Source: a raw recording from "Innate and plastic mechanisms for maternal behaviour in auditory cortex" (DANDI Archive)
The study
Mouse pups away from the nest emit ultrasonic distress calls, and virgin females can come to retrieve them while co-housed with a mother and litter. The authors imaged calcium in excitatory or inhibitory neurons of female auditory cortex during tones, recorded pup calls and calls morphed in tempo, at several stages of co-housing, to ask what is innate and what depends on experience.

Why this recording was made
It is one of many, and belongs to the baseline set from pup-naive virgins, before co-housing. Two-photon imaging in vivo of a calcium indicator (type not recorded) in inhibitory neurons; a cell brightens as calcium rises with firing. Pup calls with changed intervals between syllables were played; the session name includes 71b, which the depositors list as a prototype call. Sound times are not stored, so changes cannot be tied to a given call. One grey panel, 232 frames about 0.26 s apart (0-59.14 s on the clip clock), an excerpt from raw frames 614-847 of 1220. Running mean of 3 frames (0.8 s) and slight spatial smoothing blur fast events; fixed contrast; motion and bleaching not corrected, so the picture may shift. Scale not recorded.

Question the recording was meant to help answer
How, if at all, does the activity of auditory cortex inhibitory neurons in a pup-naive female vary while calls of different tempo are played?

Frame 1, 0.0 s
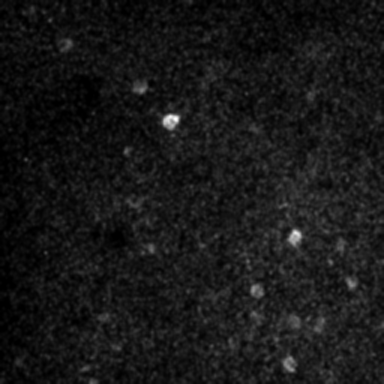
This is auditory cortex in a living, pup-naive female mouse, with a calcium indicator confined to inhibitory neurons. These GABA-releasing cells are a minority of cortical neurons, which fits the dozen or two somata scattered widely here among unlabelled, presumably mostly excitatory, neighbours. In other work, cortical interneurons are driven by thalamic and local excitatory input, and their GABA limits how strongly and for how long nearby cells answer a sound. Spikes open voltage-gated calcium channels; calcium binds the indicator and then is pumped out over hundreds of milliseconds or more, so brightness is a slow, indirect report of firing. The recording asks whether that activity varies as pup calls of different tempo play, before any maternal experience.

At this moment activity appears uneven across the population. Two well-separated somata are strongly fluorescent, several are intermediate, and many barely exceed the faint haze of neuropil. Some cells show a brighter rim around a dimmer centre, as expected if the indicator is largely kept out of the nucleus. The bright pair may be firing, but could simply hold more indicator or lie better in focus; one frame cannot separate these. Small dark gaps are probably blood vessels.

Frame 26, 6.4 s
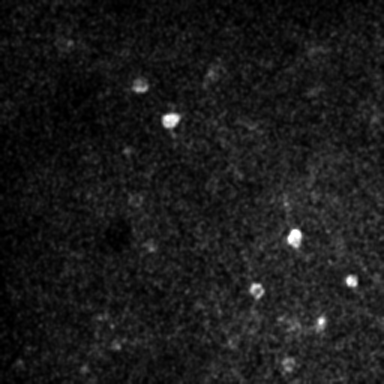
A subset of inhibitory neurons has become more active over the last few seconds, probably after a burst of excitatory input that they share at least in part. The second of the two brightest cells brightened briefly, dimmed to a low near 3 s, then climbed to well over one and a half times its starting level. Its neighbour to the right faded at first, then brightened about fivefold between 4.1 and 5.4 s. A small soma below that neighbour switched on in the same moment but more abruptly, peaking by 4.9 s. Calcium entering during repeated spikes, faster than it is cleared, would explain these rises.

The ring-shaped cell nearly doubled its signal, but mostly in the first 2 s along with the upper bright cell, as a small focus change could produce; it then stayed fairly steady while the other three rose. The lowest bright soma showed no clear trend. Cells at different depths can change oppositely with focus, so staggered changes alone prove little, but rises this large are more than a small depth shift usually causes in a soma. The lower bright cell therefore does vary its activity, while the upper one, bright throughout, remains ambiguous. Whether a call drove this, or spontaneous or arousal-related input did, cannot be told.

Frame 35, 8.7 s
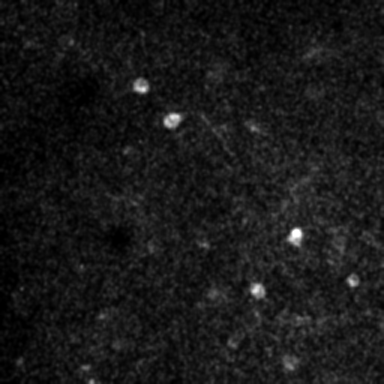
The shared active phase peaked at about 7.4-7.7 s and then began to wane. The uppermost soma joined it, rising by about a third by 7.4 s and staying high, while the lower bright neuron gained calcium and a thin process above it, probably a dendrite, became clearer. The neuropil across the right half of the field brightened by about a third at 7.2 s and subsided within a second, and the ring-shaped cell rose with it. A short wave of input to labelled dendrites and axons could do this. Other recordings in this set repeat such a wave about every 10.2 s, as repeated sound trials would, and this one falls at the same point of that cycle; but no sound times are stored.

From 7.7-7.9 s the neighbour to the right and the small soma below it faded, the small soma almost disappearing by 8.4 s, and the lower bright neuron followed. Less firing, with calcium being pumped out, could produce such a decline over a second.

A change in imaging depth, probably from brain movement, likely contributes to the last part: the ring-shaped cell's dark centre fills in, the upper bright cell gains one, and a fine neurite appears near it as the small soma vanishes. So the late dimming cannot be read as pure silencing.

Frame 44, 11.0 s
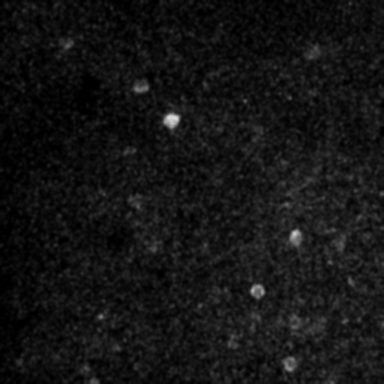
The shared active phase is probably ending, with several inhibitory neurons firing less and clearing their calcium. The lower bright neuron stayed strongly fluorescent until about 9.7 s, then lost much of its signal by 10.8 s, a time course that fits calcium being pumped out and released from the indicator. Its neighbour to the right had already dropped by 9.2 s and is now barely visible, while the uppermost of the bright somata faded mainly after 10.2 s. If these declines reflect firing, the cells did not fall silent together, so their input or intrinsic excitability probably differs.

The ring-shaped cell regained its dark centre by 9.2 s and kept it, suggesting that its imaging depth had largely recovered. This strengthens the case for real calcium decline in the lower bright neuron nearby. It does not exclude local drift, since the fine neurite also disappeared. The upper bright cell stayed bright, again with a filled centre, so its activity remains ambiguous.

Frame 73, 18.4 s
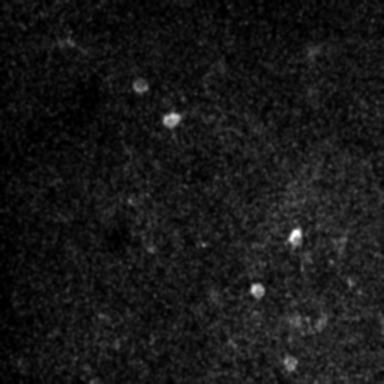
The lower bright neuron has passed through a second, weaker active phase, and some of its earlier partners probably joined it faintly. It lost calcium signal until about 13.3 s, began to rise near 14.1 s, peaked at 16.4 s at more than twice its low, and had given back about a quarter of that peak by 18.4 s. Renewed spiking that brings calcium in faster than it is cleared, followed by less firing, would explain the rise and slow fall. Its neighbour to the right roughly doubled to a small peak at 16.9 s and was faint again by 17.9 s; the uppermost soma doubled at about 16.6 s and fell back just as fast. Input was therefore probably still shared, but too weak or brief to drive the neighbour as in the first phase.

The tissue shifted sideways by about a sixth of a soma's width near 15 s, as the rise began, so a focus change could contribute. However, the cells were back in place by about 16 s, and the ring-shaped cell showed its dark centre at 17.2 s while the bright neuron stayed high, favouring real calcium entry. If the animal moved, arousal is a possible drive; a call is equally possible.

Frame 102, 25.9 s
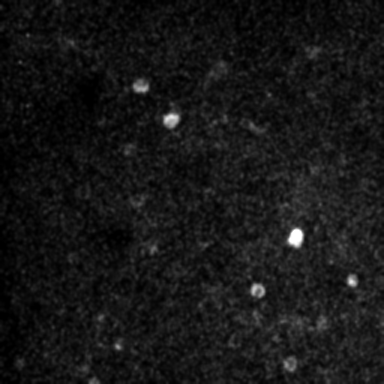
Several inhibitory neurons have probably become strongly active together again, as in the first phase. The lower bright neuron stayed at a middle level until about 22.0 s, then brightened steeply and reached the display ceiling by 23.8 s, so its true peak is hidden. The uppermost soma, more than half the field away, doubled over the same two seconds, peaked near 24.3 s and then declined. The right-hand neighbour reappeared by 23.3 s and was still gaining calcium at 25.9 s. The small soma below the ring-shaped cell brightened near 23.3 s and faded, while the one below the neighbour, prominent in the first phase, rose only weakly. Another small soma, far to the lower left, switched on abruptly at 24.6 s and peaked near 25.3 s. Such staggered partners suggest partly shared input that recruits a somewhat different set of cells each time.

The tissue shifted and blurred near 22.0 s, just as the rise began, as it had near 15 s, which makes movement-linked arousal more plausible, though two coincidences are weak evidence and a call remains possible. Focus alone is unlikely to explain it: the ring-shaped cell looks similar at 21.0 and 25.9 s, while its two neighbours are far brighter. The small soma's brief appearance near 23.3 s is less secure.

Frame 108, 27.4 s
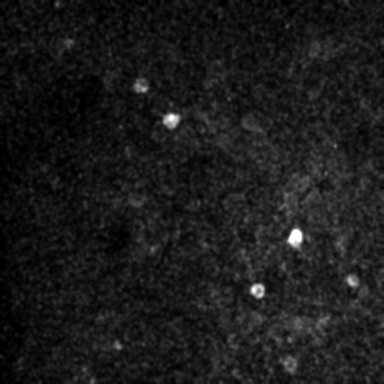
The lower bright neuron is probably still firing, or has just fired enough to keep its calcium high, since its signal stayed close to the display ceiling, slipping only slightly. Its partners are separating: the right-hand neighbour passed its peak and was dimmer by 27.4 s, the uppermost soma, already past its peak, fell again between 26.4 and 26.9 s, and the small lower-left soma lost about half its signal. These declines are expected if firing fell and calcium was being cleared. The ring-shaped cell, steady until about 26.9 s, then brightened while keeping its dark centre, perhaps a late recruitment.

From 27.1 s the neuropil also became brighter, most strongly around and above the bright neuron but across much of the field. Calcium rising in the fine dendrites and axons of labelled inhibitory cells could produce this, which would suggest a wave of input, as near 7.2 s, when the ring cell also rose. But a faint oval soma replaced a streak near the upper bright cell, and another appeared beside the right-hand neighbour, so imaging depth probably shifted too. The ring cell's rise and the neuropil signal therefore remain tentative.

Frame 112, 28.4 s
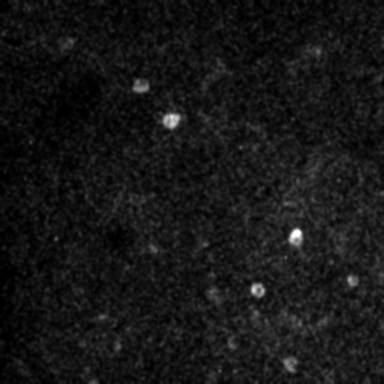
Activity in the group is easing, while a short wave passes through the labelled fine processes. The lower bright neuron lost signal from its lower half by 27.9 s, and a dimmer centre, probably its nucleus, showed there by 28.4 s; its upper part is still very bright, so calcium remains high. The right-hand neighbour dimmed further by 27.9 s, then levelled off. The ring-shaped cell stayed bright until about 27.9 s and then lost about a quarter of its signal, keeping its dark centre.

The neuropil peaked at 27.6 s, about 45% above its level before the wave, and was back to that level by 28.4 s. It brightened across much of the field, while the vessels stayed dark, so labelled tissue rather than stray light gained signal. A rise and fall alongside the ring cell fits a short wave of shared input to labelled dendrites and axons. The peak came 20.4 s after the one near 7.2 s, twice the 10.2 s interval at which such waves recur in other recordings of this set, so a sound trial is a plausible cause. However, the fine neurite near the upper bright cell appeared and vanished with the wave, so a depth change probably contributes.

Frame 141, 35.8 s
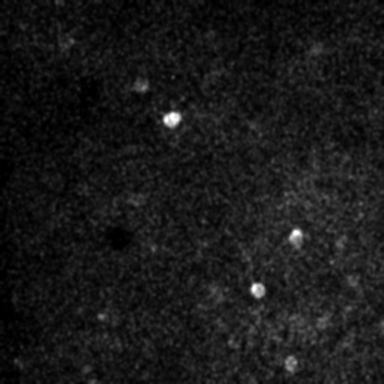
The lower bright neuron and its right-hand neighbour both brightened again to about 29.7-30.0 s, with a smaller rise in the uppermost soma, probably from a further bout of firing with shared input; the active phase then decayed. The neighbour lost more than half its signal by 31.2 s and stayed faint. The bright neuron dropped by about a quarter over the same second, rebounded briefly near 32.3 s without its neighbour, and reached its low near 34.7 s. Calcium clearance after shorter firing in the neighbour, and a last small bout in the bright neuron alone, would explain this order. The bright neuron has partly recovered by 35.8 s, perhaps the start of renewed firing, although the neuropil is brightening at the same time.

The ring-shaped cell brightened from about 33.8 s, as the bright neuron declined, but its dark centre filled in by about 34 s. The imaging plane has therefore probably shifted off its nucleus, so neither its rise nor the upper bright cell's late brightening with a filled centre is secure evidence of firing. The same shift could exaggerate the other cells' decline.

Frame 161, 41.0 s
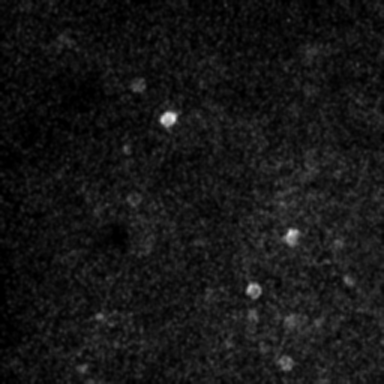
The lower bright neuron has probably fallen back to low or sparse firing, in the longest stretch so far without a strong shared burst. The partial recovery at 35.8 s did not develop: it peaked at 36.1 s, fell by about 38.4 s and then stayed well below the display ceiling. Calcium clearance with too few spikes to replace it would explain this. Its right-hand neighbour stayed faint, apart from a slight rise near 40.5 s, so neither cell shows the strong drive seen near 24-30 s.

The fine processes and the ring-shaped cell were not silent: the neuropil brightened briefly near 36.1 and 37.9 s, and the ring cell peaked near 36 and 38.5 s. The second of these waves came 10.3 s after the one at 27.6 s, which would suit a repeated sound; the first does not fit that interval.

The ring-shaped cell regained its dark centre by 37.6 s, so its imaging depth had largely recovered, yet the lower bright neuron remained dim, which favours a real fall in calcium there. The ring cell dimmed from about 39.5 s, possibly from reduced firing. However, faint somata became clearer by 41.0 s as the tissue moved sideways by about a sixth of a soma's width, so these late changes may partly reflect depth. Whether calls were playing is unknown.

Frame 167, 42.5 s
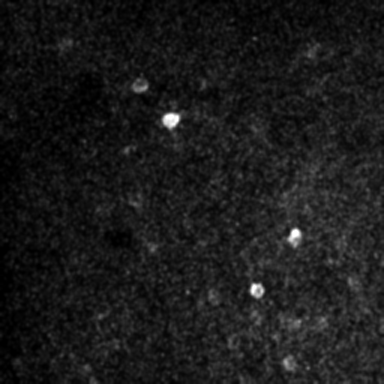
Several of the labelled inhibitory neurons may be starting to fire more again, though a change in imaging depth could explain part of this rise. Until about 42.2 s only the upper tip of the lower bright neuron looked brighter while its lower half dimmed slightly, so the plane was probably just cutting the soma differently. Between 42.2 and 42.5 s both halves gained signal, as expected when calcium enters the whole indicator-filled cytoplasm. The ring-shaped cell and the upper bright cell climbed gradually from about 41 s, and the uppermost soma, the small soma below the right-hand neighbour and the neuropil rose in the last half second. Such a joint change would suit a shared input.

The tissue had shifted sideways at 41.0 s and was back in place by about 41.5 s, so this rise, like those near 15 and 22 s, followed a movement; arousal is again possible. The uppermost soma also changed from a filled disc to a cup, and a fine process by the upper bright cell showed briefly, both consistent with a depth shift. The right-hand neighbour, a partner in earlier bursts, stayed faint, so this is not a full repeat of that shared activity.

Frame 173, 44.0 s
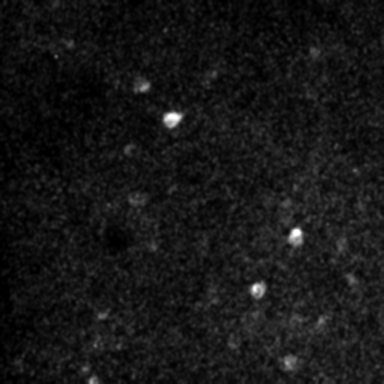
The shared rise continued for almost a second and is now fading. The lower bright neuron kept gaining calcium until about 43.3 s, when its lower half had filled in and its signal was about half as high again as at 42.2 s; it dimmed slightly by 44.0 s. The small soma below the right-hand neighbour, active in the first phase, rose with it to a modest peak at 43.3 s and fell back by 44.0 s. These parallel changes through whole somata favour real calcium entry. The neuropil was brightest at about 42.8 s and had largely faded by 43.5 s, as might follow a short wave of calcium entry into labelled dendrites and axons. The upper bright cell peaked at 42.8 s and lost some signal, and the ring-shaped cell eased a little.

Depth changes still compete with this reading: a short process below the upper bright cell disappeared and the ring cell's rim became lopsided. The right-hand neighbour stayed faint, so the strong joint firing seen near 24-30 s did not recur. This wave also came about 5 s after the one near 38 s, so it does not fit a 10 s repeat.

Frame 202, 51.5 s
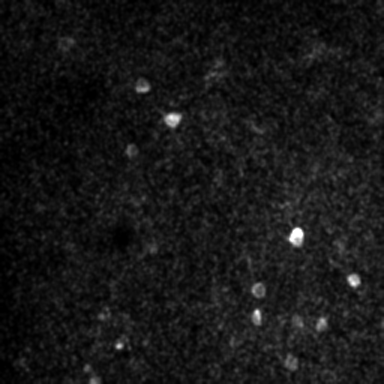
Several inhibitory neurons have become active together again, but in two steps. The lower bright neuron lost calcium signal until about 45.6 s, then rose alone to a steady high level by 47.6 s while its right-hand neighbour stayed dim. Between about 49.9 and 50.9 s, with the bright neuron unchanged, three other cells switched on almost at once: the neighbour tripled its signal, the small soma below the ring-shaped cell rose more than threefold, and the small lower-left soma seen near 25 s reappeared. The small soma below the neighbour, a partner in the first phase, joined modestly by 51.5 s. A second input reaching these cells but hardly changing the bright neuron, or a higher threshold in them, would explain the delay; their near-synchrony argues for shared drive.

The ring-shaped cell went the other way, losing more than half its signal between 44.5 and 50.7 s. Reduced firing, perhaps through inhibition from other interneurons, could explain this, but the movie cannot show such a connection. The tissue shifted repeatedly between about 46.5 and 50 s, and the upper bright cell dimmed too, so a depth change probably contributes to those falls and could exaggerate the small somata's rise. A call or arousal remains possible as the drive.

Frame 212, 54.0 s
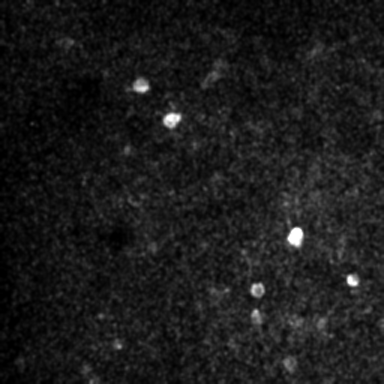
The shared active phase is continuing, with the balance among its members changing. The lower bright neuron eased until about 52.7 s and then gained more calcium: its dimmer lower centre filled in by about 53.5 s and the whole soma is at the display ceiling by 54.0 s. The thin process above it, probably a dendrite, became clearer from 53.3 s, as expected if calcium also rose there. Its right-hand neighbour followed a similar course and ended slightly stronger, and the uppermost soma nearly doubled between 52.7 and 53.8 s, close in time with the bright neuron. The ring-shaped cell stayed dim until about 53.8 s and then brightened around a still-dark centre, which favours real calcium entry. Its low level alongside the others therefore did not last, weakening my guess that it was being inhibited as they fired.

The small soma below the ring cell lost about a third of its signal between 52.7 and 53.3 s, and the lower-left soma faded from 52.2 s onward, so both probably fired less, although the former was recovering slightly at 54.0 s. Other faint somata also faded by 54.0 s and the upper bright cell brightened with an altered outline. A depth shift thus probably contributes, making these smaller changes less secure as firing changes.

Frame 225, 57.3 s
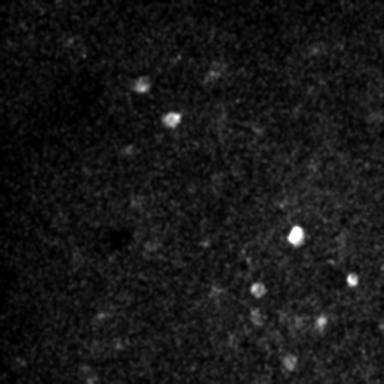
The shared active phase continues in its two strongest members, and a first-phase partner has been recruited again. The lower bright neuron stayed close to the display ceiling for the whole 3.3 s, apart from a slight dip near 54.8 s, so ongoing spikes probably kept calcium entry matched to clearance, although any variation above the ceiling is hidden. Its right-hand neighbour dipped near 55.0 s, peaked near 56.1 s and was easing by 57.3 s, which fits sustained but weakening firing.

The small soma below the neighbour, which had fired near 5-8 s, began to brighten by 56.1 s, nearly doubled to a peak near 56.8 s and then dimmed slightly, as a short, late burst would produce. The small soma below the ring-shaped cell flickered up near 54.3 and 56.3 s and had nearly faded by 57.3 s, while the ring cell changed little overall. The neuropil also brightened briefly and weakly near 54.3 and 56.3 s. Opposite changes in such close cells could come from a small depth shift, and the late soma's outline did change. The uppermost soma and the upper bright cell both lost signal with altered outlines, so their decline is not secure evidence of reduced firing.

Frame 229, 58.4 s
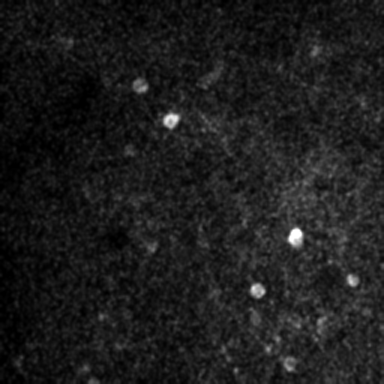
The shared active phase is weakening, while the surrounding fine processes probably take up calcium. The right-hand neighbour lost about a third of its signal by 58.4 s, and the lower half of the lower bright neuron fell below the display ceiling as its upper part stayed saturated, as expected if firing eased and calcium was being cleared. The small soma below the neighbour faded within about a second, fitting a short burst.

From 57.9 s the neuropil brightened over much of the field, most strongly above the bright neuron, and the ring-shaped cell's rim rose around its dark centre. The same pairing appeared near 7 s, 27.6 s, 38 s and 42.8 s. Most of these waves, though not that at 42.8 s, fall on multiples of about 10.2 s, an interval that also recurs in other recordings of this set, so repeated sound trials are a plausible cause; none was clear at the expected point near 48 s, and no sound times are stored. The bright neuron and its neighbour follow no such interval.

Depth changed too: the upper bright cell gained a dark centre, the fine neurite near it reappeared, and the small soma broke into an irregular outline. Its fading, and part of the other changes, may therefore not reflect firing.

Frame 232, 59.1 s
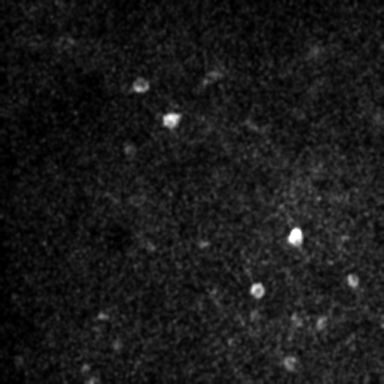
The lower bright neuron is probably still firing at a reduced level: its lower half gained signal again by 58.9 s and then slipped back, while its upper part stayed at the display ceiling. A thin process above it, probably a dendrite, also stands out more by 59.1 s. Its right-hand neighbour almost stopped dimming and held an intermediate level, consistent with weaker firing.

The neuropil peaked at about 58.6 s and had lost roughly half of its rise by 59.1 s, as calcium clearance after a short wave of input would produce. But the fine neurite by the upper bright cell vanished as the neuropil fell, that cell's dark centre filled in, and the uppermost soma became a cup, so a depth shift probably contributes. Thin processes change brightness with depth more readily than somata do (PMC7318612 makes this point for synaptic boutons), so the neuropil signal is less secure than that of the bright neuron. The ring-shaped cell kept a bright rim around a clearer dark centre, with no secure change in firing.

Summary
Inhibitory neurons in auditory cortex release GABA onto nearby cells; in other work, this limits the strength and duration of sound responses. Spikes admit calcium, which the indicator reports slowly. Here, a few neurons varied strongly while others remained faint or ambiguous. The lower bright neuron and its right-hand neighbour probably shared strong active phases near 5-9 s, 23-31 s and 50-58 s, and a weak one near 16-17 s. The uppermost soma, over half the field away, rose in all of these. Small somata joined selectively: one below the neighbour near 5-8 s and again at 57 s, another below the ring-shaped cell briefly near 23 s and strongly from 50 s, and one at the lower left near 25 and 51 s. This suggests partly shared input with different excitability or other inputs. The bright neuron was high without its neighbour at 47.6-49.7 s, and both were low near 38-41 s. At 59.1 s the bright neuron was still high and its neighbour intermediate. The ring-shaped cell did not follow the pair but often rose with brief brightenings of the neuropil. Changing outlines show that imaging depth varied, so many smaller changes are not secure evidence of firing.

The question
The movie answers this partly. It supports varying activity in some inhibitory neurons of a pup-naive female, but does not show whether call tempo causes it. The best evidence is the lower bright neuron and right-hand neighbour: the neighbour is dim at 49 s while the bright neuron is strong, both are low near 38-41 s, and both are bright at 51.5 s. These differences recur and last seconds, so focus alone is an unlikely explanation. Sound times are not stored, but brief neuropil brightenings at multiples of about 10.2 s here, and at that interval in four of five other recordings of the set, hint at repeated sound trials. They do not reveal which call or tempo was played, so tempos cannot be compared. The pair's phases did not follow this interval. One excerpt from one animal also cannot show what depends on experience.

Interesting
1. The pair and the uppermost soma were repeatedly co-active, as they also were in a second recording of the same field, yet the bright neuron can lead its neighbour by seconds. They may share one input while the bright cell has another or a lower threshold. Fairly sure of the co-activation, unsure of its cause. Motion-corrected correlations across trials, then paired recordings with cell-type markers, would test this.

2. Tissue shifts near 15, 22, 41 and 47 s coincided with or preceded rises in the lower bright neuron, while the ring and upper bright cells showed no such overall link. Arousal or movement may recruit it, perhaps through neuromodulators; in other work, individual auditory cortex neurons, including somatostatin cells, go up or down with arousal (PMC10216262). Low to moderate confidence: movement changes focus, the first phase had no large shift, and the link was weak in the second recording. Track pupil and running, image a calcium-insensitive marker alongside, and block cholinergic or noradrenergic receptors.

3. Neuropil brightened briefly near 7.2, 27.6, 37.9 and 58.6 s, all multiples of about 10.2 s apart, and the ring-shaped cell often rose too. This could be a sound-evoked wave in labelled dendrites and axons, with the ring cell a candidate sound-driven neuron. Moderate confidence in the interval, low in the cause: it was absent near 48 s, other brightenings (36.1, 42.8, 54.3, 56.3 s) fell between, and depth changed during some. Align raw neuropil signal to stimulus times, compare with silence, and image several depths.

